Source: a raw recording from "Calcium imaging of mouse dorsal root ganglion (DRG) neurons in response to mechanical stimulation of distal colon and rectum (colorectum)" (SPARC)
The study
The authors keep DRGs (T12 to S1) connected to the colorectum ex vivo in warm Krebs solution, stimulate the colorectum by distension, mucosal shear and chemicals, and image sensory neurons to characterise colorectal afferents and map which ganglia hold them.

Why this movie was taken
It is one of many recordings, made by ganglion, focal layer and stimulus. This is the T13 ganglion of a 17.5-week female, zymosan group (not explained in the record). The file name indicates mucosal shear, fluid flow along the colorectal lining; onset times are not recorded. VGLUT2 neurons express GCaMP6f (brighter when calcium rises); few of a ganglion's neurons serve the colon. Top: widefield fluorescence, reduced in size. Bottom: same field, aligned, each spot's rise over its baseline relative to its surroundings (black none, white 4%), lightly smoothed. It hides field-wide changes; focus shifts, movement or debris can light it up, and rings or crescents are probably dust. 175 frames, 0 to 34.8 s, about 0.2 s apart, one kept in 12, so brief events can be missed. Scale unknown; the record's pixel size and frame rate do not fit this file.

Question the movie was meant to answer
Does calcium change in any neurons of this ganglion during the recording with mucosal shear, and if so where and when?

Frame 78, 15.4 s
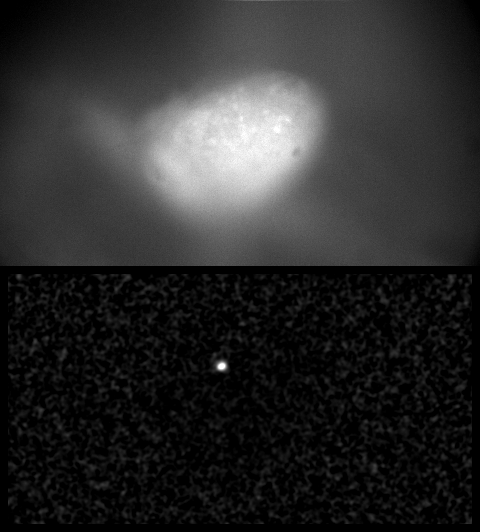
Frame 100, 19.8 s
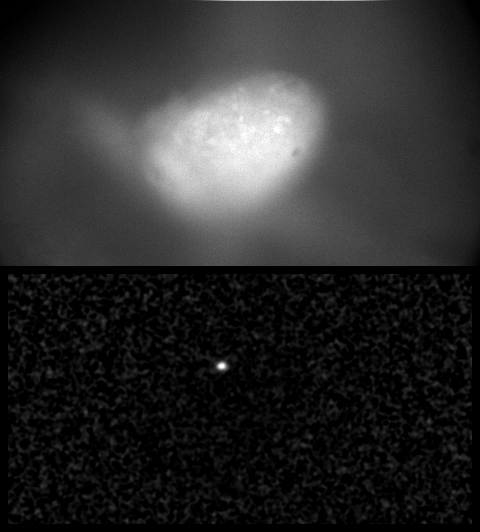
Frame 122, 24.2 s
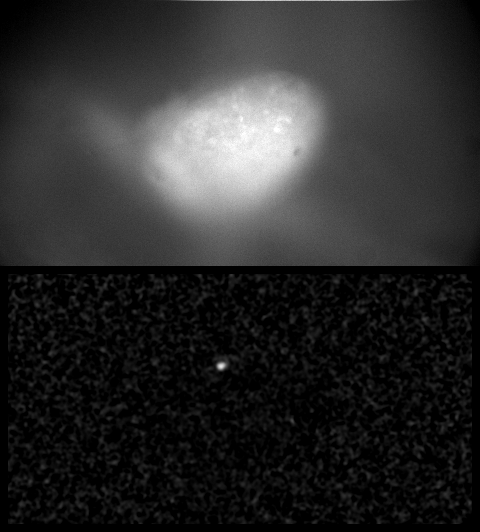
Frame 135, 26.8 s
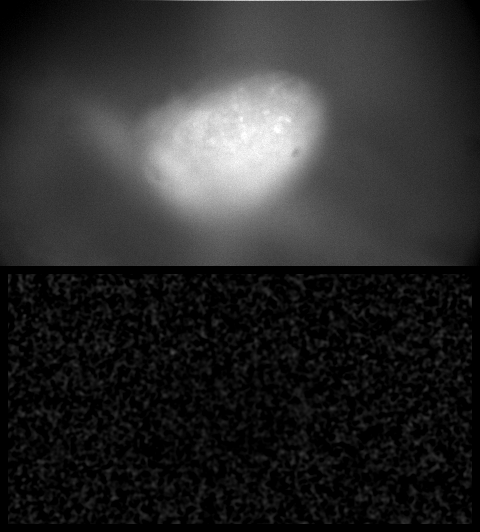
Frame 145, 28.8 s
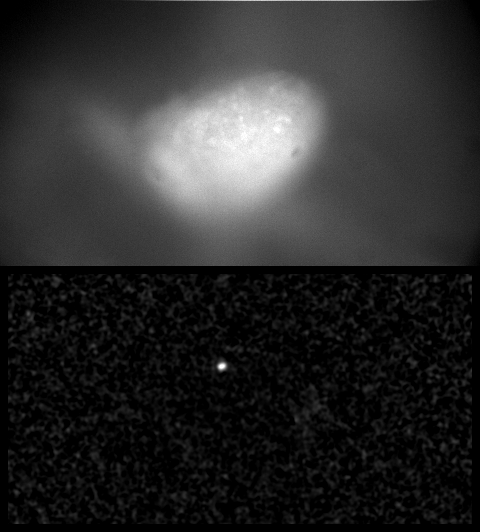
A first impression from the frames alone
One neuron fires in repeated long discharges separated by sub-second silences. Seen: the same soma-sized site loads calcium from about 14.6 s and is back at the noise by 26.4 to 26.8 s. It loads again from about 27 s, is lost by 33.0 s, and rises once more from 33.6 s to the last frame. It stays confined to one place, with the ganglion still and the other bright somata steady. Onsets are about 12 s and then 6 to 7 s apart, and the second episode is shorter and smaller than the first. Established: spikes invading a DRG soma raise GCaMP, and a single steady stimulus to an adapting ending would usually give one declining response. Inference: repeated near-complete stops and restarts point to pulsed drive (flow pulses or gut contractions) or to intrinsic or inflammation-related ectopic bursting. Which of these is open, because the background gives no onset times. With three episodes, the last cut off, shortening intervals are not established.

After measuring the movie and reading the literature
One gut-ganglion neuron fires in separate long episodes
In one recording of a mouse ganglion linked to the colon, one nerve cell's calcium rose in three episodes lasting seconds, and because the same cell was also weakly active in all three other recordings of that ganglion, often before any stimulus seemed to begin, it looks more like ongoing uneven firing than a plain answer to fluid flow, though no recording without a stimulus exists to prove it.

Sensory neurons of the colon are usually sorted by whether they answer a stimulus. The question is whether one T13 neuron that fires in separate long episodes follows the stimulus or fires on its own. The tests that would decide, no flow, nerve block and a flow log, are not available.

The observation holds for one soma in one movie. In the raw fluorescence it rises at 14.6 s to about 11%, falls unevenly by 26.2-26.8 s, rises again to about 7%, falls by 33.0-33.4 s and is rising at the end. None of 300 control sites comes close, the footprint is constant, and motion, focus and light do not explain it. Averaging and the smoothed panel did not create it; sparse sampling could hide short gaps.

The 'silences' do not hold as stated. Signal in both gaps stays about 1.2-1.3% above the quiet level, beyond the 99th percentile of controls, so complete stops are not shown. The cell was also weakly active at 1.6-3.0, 10.2-11.0 and 12.0-13.8 s.

The tissue offers a stimulus clue. The ganglion makes small steps near 5-6 s and 27-27.6 s in 3 of 4 shear movies; L6 has weaker ones at 6.2 and 29.4 s. I infer flow on and off. Three S1 neurons begin to respond at 5.6-6.0 s, which fits. On this clock the T13 neuron fires before flow, rises strongly 9 s late and rises twice at or after flow end. The second rise steepens close to the flow-off step, but an onset near a flow edge is expected by chance about 10% of the time.

At the aligned position the same soma is weakly active in 3 of 3 other movies of this ganglion, with 0 of 300 controls as large in each, and in the first 4 s of both distension movies. The large episodes recur in 0 of 3. This favours ongoing uneven firing, about 55%. A late effect of flow or gut contraction remains possible, since the largest activity falls in the inferred flow window.

Inflammation need not be the cause: one saline S1 neuron responds promptly, falls near baseline, then restarts with 4 peaks, 3 after flow end. One mouse per group leaves zymosan untested.

The nearest opened paper reports spontaneous firing of colon afferents in rat colitis. The source paper, on males only, does not describe this pattern in the parts read. What remains new is one cell's episodic time course.

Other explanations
1. Delayed response to flow, or to gut contractions set off by it; about 30%. For: main episode inside the inferred 5.2-27.6 s window; this soma's activity is much larger here than in the 3 other movies; the gut was not recorded. Against: activity before inferred flow, 2 rises at or after flow end, no other soma strongly joins, no relation to ganglion motion.
2. Response to flow stopping (second episode only); about 10%. For: steep rise at 27.6-27.8 s. Against: a rise already at 27.0-27.4 s that 0 of 300 controls match (it may include leftover signal from the first episode); no clear equivalent in layer 2. By chance at least one of three onsets falls within 0.3 s of a flow edge about 10% of the time.
3. Pulsed flow; under 5%. No repeated steps of similar size between about 6 and 27.6 s; small pulses might not move the ganglion.
4. Inflammation-driven ectopic bursting: a possible cause of the ongoing firing, not separable from it. Against its being needed: one saline S1 neuron (y94 x227) responds from 5.6 s, falls to 0-1.5% by 21-23 s, then restarts with 4 peaks at prominence 2.5% (24.6, 28.8, 31.4, 32.8 s), 3 of them after the inferred flow end. One mouse per group is no test.
5. Focus, motion, illumination or dust; under 1%.

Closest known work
Nearest opened: PMC7811974 (in parts): after rat colitis, spontaneous activity in double-labelled colon/skin C-fibre neurons averaged 0.33 Hz, none in normal rats. Same: ongoing firing of afferents after gut inflammation. Differs: rat, in vivo, S1/L6, electrical, defined over 3 min.
PMC11017743 (opened in parts): spontaneous calcium transients in mouse L4 ganglion in inflammatory pain, silenced by lidocaine on the nerve. Same: ongoing activity by calcium imaging. Differs: somatic, in vivo, GCaMP6s.
PMC6513768 (opened in parts): same approach in L5-S1; Figure 3C described as a typical shear response; no spontaneous firing found with the words searched.
PMC7991386 (opened): same method; classifies responses only, in the parts read.
PMC3791392 (opened in parts): ongoing discharge of colon afferent endings under held stretch with muscle paralysed.
PMC12140901 (not opened; abstract): clustered firing of neighbouring neurons after nerve injury; here one cell fires.
Left as new: only the episodic time course of one T13 neuron in this preparation, and one S1 example that is clearer.

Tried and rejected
Full silence between episodes: tested and came out against.
Position bias: the first test of the same soma in other movies used a local peak search. Repeated at fixed positions and with controls given the same search: 0 of 300 and 0 of 150 controls as large in every movie. In the earlier control set, which included other active cells, 0.7% and 1.3% of controls matched in the two distension movies.
Processing as a cause: the bottom panel is smoothed in time and clips near 250, so it distorts size and shape; the raw panel gives the same episodes. The ratio to an annulus removes field-wide change, but raw soma brightness shows the same rises. Keeping one frame in 12 (about 5 per second) cannot create episodes of 6-12 s but hides single spikes and could hide short gaps or merge bursts. The excerpt ends during the third episode.
Motion, gain, scale, rotation and focus: no explanation.
Drive estimate with assumed decay constants 0.5-1.5 s gave near-zero values in the gaps, but length depends on the constant and the residual signal limits it.
First peak search over whole frames was dominated by dark corners and borders.
Simultaneous layers 1 and 2: rejected by inference, the 11% episode is absent in layer 2.
The S1 count in my first draft ('about six') was by eye; it is 4 at prominence 2.5% and 3 at 4%.
S1 site y94 x248 has a noisy baseline (SD 1.83%) and was not used. Period or shortening intervals: not testable with three episodes.

